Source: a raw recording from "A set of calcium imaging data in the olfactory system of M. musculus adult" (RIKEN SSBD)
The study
In vivo two-photon GCaMP imaging of the adult mouse olfactory system, from sensory neurons to mitral/tufted cells, comparing activity during nasal airflow and during odors.

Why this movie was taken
It is one trial of many in a series on mechanosensory (airflow) responses, not chosen for what it shows, and may be uneventful. It films olfactory sensory neuron cell bodies in the epithelium under artificial sniffing (one cycle per 0.6 s, inferred), then probably an unnamed odor. Site and odor are inferred from the folder name "OE_odor"; the GCaMP variant is not recorded. Both panels show the same 509 x 24 µm strip (0.66 µm per pixel, enlarged 3x). Top: gray fluorescence, lightly smoothed. Bottom: dF/F against the mean of 42-47 s, blurred 3 µm: black no change; red +18%, yellow +48%, white +90% or more; blue -15%, cyan -30%. The 282 frames, 0.106 s apart, each average 3 scans and cover 30.0-59.8 s of a 60 s recording. Stimulus times are not recorded; odor onset near 49 s is inferred from sampled trials of the series. There is no motion or bleaching correction, detector offset is not subtracted, and airflow may move the tissue.

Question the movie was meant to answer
Does fluorescence in these cell bodies change during artificial sniffing or the probable odor period, and if so, where and when?

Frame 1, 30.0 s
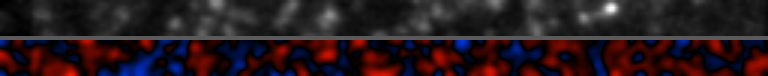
Olfactory sensory neurons are bipolar cells: a dendrite ends in odor-sensing cilia in the nasal mucus, and an axon runs to the olfactory bulb. In mice, each mature neuron typically expresses one odorant receptor. Binding drives Golf and adenylyl cyclase III, cAMP opens CNG channels, calcium enters, and chloride efflux through anoctamin-2 adds depolarization. Spikes then open voltage-gated calcium channels in the soma, so somatic GCaMP reports mainly that last step. Other work shows that some of these neurons also respond to airflow pressure through the same cAMP cascade, so artificial sniffing alone could raise their calcium before the probable odor tests them chemically.

Here the strip holds many dim, roundish GCaMP-containing somata and one much brighter cell with a fainter neighbor. That brightness may reflect more indicator, better focus or higher resting calcium; a single frame cannot tell. Relative to the later 42-47 s baseline, small increases and decreases are interspersed, with increases somewhat more common, and they do not clearly outline the somata. No neuron is convincingly active. This looks like resting fluorescence with photon noise, and the slight positive bias could come from later bleaching, tissue movement or a weak airflow-related calcium elevation.

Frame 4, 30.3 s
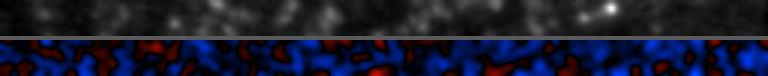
The neurons still show no distinct response. Over these 0.3 s the strip slips from slightly above the later baseline, through a mixed state, to mostly slightly below it, with the sharpest step in the last 0.1 s. The dip spans somata and the dim spaces between them, and the bright cell joins it, going from about 5% above to 5% below its resting level. Cells with different receptors would be unlikely to shed calcium together so quickly: somatic calcium clearance and GCaMP unbinding usually take several tenths of a second or longer.

A shared cause is more likely, such as a slight axial shift of the epithelium with airflow, since the somata hold their positions in the plane, or a fluctuation in laser or detector output. The interval is about half the inferred sniff cycle, but one dip cannot establish rhythm. The reversal also weakens the earlier bleaching and sustained-calcium explanations for the positive bias, since neither should change sign this fast.

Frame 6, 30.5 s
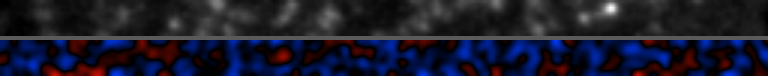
The olfactory sensory neurons stay near rest, with no sign of a calcium response to airflow confined to one cell. The strip remains mostly slightly below the later baseline and becomes somewhat more mixed by 30.5 s. Individual specks change place from one 0.1 s sample to the next, as photon noise does. A spike burst that opened somatic calcium channels should instead produce a rise in one cell that outlasts a single sample, because GCaMP usually decays over several tenths of a second. The dip is deepest at 30.4 s, when the bright cell and its neighbor fall with the dim tissue, each to about 7-8% below rest, and it partly lifts in the next sample. Photon noise is independent from cell to cell and would not lower them all together, so a slight focus shift or another shared cause explains it better than noise or calcium loss.

Only 0.5 s has passed, just short of one inferred 0.6 s sniff cycle, so the absence of a return to the initial positive bias does not yet test for sniff-locking.

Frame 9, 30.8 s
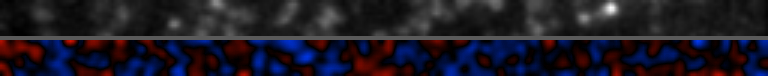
The olfactory sensory neurons still give no response confined to one cell, but the shared dip has lifted. Within one 0.1 s sample, at 30.6 s, the strip goes from mostly slightly below the later baseline to an even or slightly positive mix. It stays there at 30.7 s and leans weakly negative again in places by 30.8 s. The bright cell joins the recovery, going from about 8% below rest at 30.4 s to about 5% above it at 30.6 s. A weak rise in the dim tissue beyond it lasts about two samples and outlines no soma.

This recovery comes about 0.6 s after the initial positive bias, one inferred sniff cycle, so a sniff-locked component is now possible, though one swing cannot separate rhythm from chance. Because the swing is fast and spans somata and the spaces between them, slight focus movement with airflow, or another shared source, remains likelier than neurons with different receptors gaining and clearing calcium in unison.

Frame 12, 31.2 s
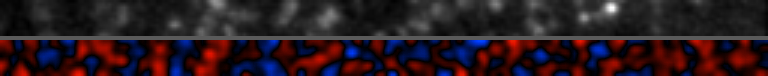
The olfactory sensory neurons still give no lasting somatic calcium response, but the shared fluctuation now looks rhythmic. The strip sinks into a broad dip at 31.0 s, becomes mixed at 31.1 s and is mostly slightly above the later baseline by 31.2 s. Together with the positive phases at 30.0 s and 30.6-30.7 s, that gives three highs about 0.6 s apart, matching the inferred sniff cycle. This strengthens the case for a sniff-linked component, though two cycles without a recorded airflow trace remain weak evidence.

The rise takes about 0.2 s, which GCaMP could follow, so speed alone does not exclude calcium. The somata take part as strongly as the spaces between them: from lows to highs the brightest structures gain roughly ten times as much fluorescence as the dimmest, and the bright cell gains about 8%. A fixed amount of background light added everywhere would raise all of them equally, so it cannot be the main cause. A change that scales with each cell's own brightness fits better: slight movement of the epithelium through the focal plane, a change in excitation or light collection, or weak calcium shared by many neurons.

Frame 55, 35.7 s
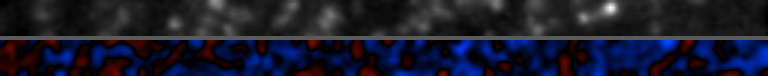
The olfactory sensory neurons remain near rest after several more inferred sniffs: no soma shows a sustained rise, and the somata keep their positions, so airflow has not left a visible build-up of calcium. The shared fluctuation persists. The strip is low at 34.7 s, high at 34.8-34.9 s, low at 35.2-35.3 s, high again at 35.4 s and low by 35.7 s. Over the cycles so far the period is 0.60 s and the swing holds steady at about 2% either side of rest, so it follows the inferred sniff rhythm and is not fading.

The somata do not all share it equally. The bright cell swings about 5% either side of rest and a few other somata by 6-8%, while some barely change and a few dim slightly as the rest brighten. That mixture fits the epithelium moving slightly through the focal plane with each sniff, carrying some somata into focus and others out. Weak airflow-driven calcium in the strongly swinging neurons remains possible, since other work describes mechanosensory responses in these cells (PMC9354957), but it would not explain the cells that dim in step.

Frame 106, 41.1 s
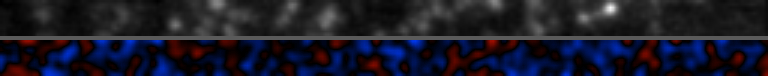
The olfactory sensory neurons are in much the same resting state after roughly nine more inferred sniffs. No soma has brightened lastingly, and the bright cell and its neighbor keep their places, so repeated airflow has produced no visible calcium build-up or gradual loss of response.

The shared fluctuation persists: the strip is high at 40.3-40.4 s, mostly low at 40.7 s, high again at 40.8 s and mostly low by 41.1 s. Over all cycles so far its period is 0.60 s, with a quick rise and a slower fall, and its size has not changed. Three other trials of this strip show the same period with nearly the same phase at the same recording time, so an external device sets it; the animal's own breathing would drift between trials. That fits artificial sniffing.

The same somata swing strongly on each cycle, others hardly at all, and a few dim as the rest brighten. A laser or detector fluctuation would scale all cells alike, so slight focus movement with each air pulse fits better, although weak airflow-driven calcium in some neurons is not excluded.

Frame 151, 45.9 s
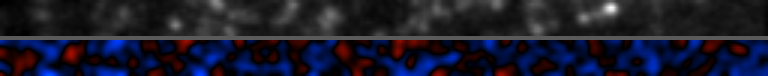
The olfactory sensory neurons remain at rest after roughly eight more inferred sniffs. The same somata lie in the same places, none has gained a lasting signal, and the bright cell and its neighbor look much as they did at 41.1 s. This interval enters the 42-47 s reference period, so an average near zero is built in. The similar resting pattern before and within it, however, argues against much bleaching, lasting focus drift or calcium accumulation since 41.1 s.

The shared fluctuation continues around this stable state: low at 44.7-44.8 s, high at 45.1 s, low by 45.5 s, high at 45.6 s and mostly low again at 45.9 s. The sampling step is 0.1 s, so single spacings look like 0.5 or 0.6 s, but over the whole record so far the period is 0.60 s, the inferred sniff cycle. The swing has kept the same size and soma-by-soma pattern for more than 25 cycles, with no sign of the adaptation expected if receptor-driven calcium dominated it, so slight focus movement remains the likelier cause. Any odor response should stand out from this swing by lasting longer and following particular somata.

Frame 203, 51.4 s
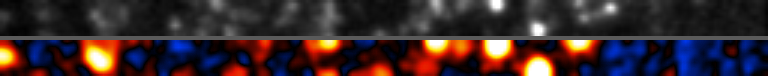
A scattered subset of olfactory sensory neurons raises its somatic calcium, the first clear cell-specific response. The first soma leaves baseline at about 48.4-48.5 s and several others follow by 48.8 s; all seven strong responders reach half of their rise between about 49.0 and 49.4 s. Some climb in steps one sniff apart: the responder nearest the bright cell jumps at about 49.2 s and again at 49.7 s, as if each sniff delivered more stimulus. They stay high through 51.4 s, about five sniffs after onset. The two strongest, about a third as bright as the bright cell at rest, now rival or outshine it, while it barely changes. A few others rise weakly.

Unchanged positions, and rises beside unresponsive cells, argue against tissue movement. Neurons whose receptors bind the probable odor would fire through the cAMP cascade and admit calcium, while neighbors with other receptors stay quiet. The same cells respond at 48.4-48.7 s onward in three other trials, so a timed stimulus is responsible. The sniff-linked swing in quiet tissue keeps its size and rhythm across the onset, which argues against a changed airflow.

Responders below the top of the scale still rise and dip with that swing, near 50.4-50.6 and 51.0-51.2 s; those at the top could hide it.

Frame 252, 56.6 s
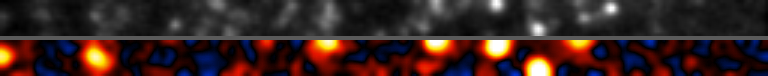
The same olfactory sensory neurons still hold raised somatic calcium about 8 s after onset, but several have partly declined. The two strongest stay near or above the top of the dF/F scale, yet both are dimmer in raw fluorescence than at 51.4 s. The responder nearest the bright cell has lost about half of its rise, one far across the strip has also weakened, some weak responders have faded, and another responder is about as strong as before. The responder at the far edge of the strip was slower, staying near its peak until about 54-55 s before easing. This unevenness argues against bleaching or focus drift as the only cause.

Adaptation probably contributes: in these neurons, calmodulin-dependent feedback desensitizes CNG channels (PMC7198493), while continued firing can keep somatic calcium elevated. Falling odor delivery, or slow recovery after an unrecorded odor offset, would look similar.

The sniff-linked swing continues, high at 55.8-55.9 s, low at 56.1-56.2 s and high again at 56.4 s. The mid-strip and near-bright responders rise and dip with it by about 5-6% either side of their mean, on top of a sustained signal. The mid-strip one swings about twice as strongly, relative to its brightness, as before the odor, so sniff-by-sniff calcium may be added to the movement, though a responder moving slightly in focus could do the same.

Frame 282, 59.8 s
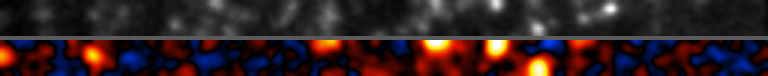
The responding olfactory sensory neurons are slowly losing somatic calcium, but all seven strong responders remain above baseline as the recording ends, about 11 s after onset. The responder nearest the bright cell has fallen to about a quarter of its peak, the two farthest across the strip and a mid-strip one have weakened to roughly half, and the two strongest are dimmer again, while one beside them stays near the top of the scale. The bright cell holds steady on average, so bleaching alone is unlikely. Adaptation, falling odor delivery, or calcium extrusion after an unseen odor offset could all produce this uneven decline.

The sniff-linked swing is high at 58.7-58.9 and 59.4-59.6 s, and low at 59.0-59.3 and 59.7 s, matching the inferred sniff cycle, with the same size as before the odor. The mid-strip and fading responders still rise and dip with it; sniff-by-sniff calcium or slight focus movement could account for that.

Overall, sniffing alone produced no sustained cell-specific response, only a small sniff-linked swing of uncertain cause that some somata shared more than others, whereas a sparse subset responded strongly during the probable odor period.

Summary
Each olfactory sensory neuron typically expresses one odorant receptor. Receptor binding drives a cAMP cascade, and the resulting spikes admit calcium at the soma, where GCaMP reports it. From 30 s to about 48.4 s the neurons showed no sustained response under artificial sniffing. A small, steady swing of about 2% either side of rest, with a period of 0.60 s, ran through somata and dim tissue, with the same period and nearly the same phase in three other trials of the strip. The first responder leaves baseline at about 48.4-48.5 s, and all seven strong responders reach half of their rise by about 49.0-49.4 s, while neighbors stay quiet, as expected if only some receptors bind the probable odor. The same cells respond in the other trials. The responses outlasted many sniffs, then declined unevenly. The kymograph cell, among the two strongest, passed the clipped ceiling at about 49.2 s and fell below it only after about 58.5 s; the responder nearest the bright resting cell fell to about a quarter of its peak, and all seven stayed above baseline at 59.8 s. Adaptation, falling odor delivery or recovery after an unseen offset could explain the decline.

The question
Yes for the probable odor, partly for sniffing. During the probable odor period, fluorescence clearly rises in seven scattered somata, plus a few weaker ones, starting at 48.4-48.8 s and persisting at 59.8 s. The odor time is itself inferred, so its half-second difference from this onset means little. The sniff-linked swing in quiet tissue keeps its size and rhythm across the onset, which argues against a change in airflow as the cause, though no airflow trace exists. Before the odor, fluorescence follows the sniff cycle (for example low at 31.0 and 35.7 s, high at 31.2 and 40.8 s), but unequally: the bright cell swings about 5% either side of rest, a few somata by 6-9%, some hardly at all, and a few dim as the rest brighten. Its external timing ties it to the stimulus apparatus. Movement and weak calcium cannot be fully separated. Sniffing was already under way, so a response to its start would be missed.

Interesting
1. Responders rise and decline at different rates: the edge responder peaked several seconds after the others, and one beside the two strongest hardly declined. Receptors with different affinities may drive different firing and adaptation, or odor may arrive and clear unevenly. The difference is clear, the cause uncertain, and clipping hides early peaks. Test with a concentration series, a recorded odor trace, unclipped dF/F and CNG channels that resist calmodulin.

2. The two strongest responders were about a third as bright as the brightest resting cell, which showed no sustained response. Its receptor may simply not bind this odor; high resting calcium or extra indicator could also explain its brightness. The contrast is clear, its meaning is not. Test with an odor panel, forskolin to drive the cascade directly, and a calcium-insensitive reference fluorophore.

3. The sniff-linked swing may be mechanical, or weak airflow-driven calcium in some neurons. It is larger in brighter structures, so a fixed added background cannot explain it, and the few somata that dim in step favor slight movement through the focal plane, with moderate confidence. After the odor the mid-strip responder swings twice as strongly relative to its brightness, so sniff-by-sniff calcium may join it there; other work finds odor responses in these neurons locked to breathing (PMC9354957). Test by varying sniff rate, logging airflow, imaging a reference dye, and blocking or deleting CNG channels.

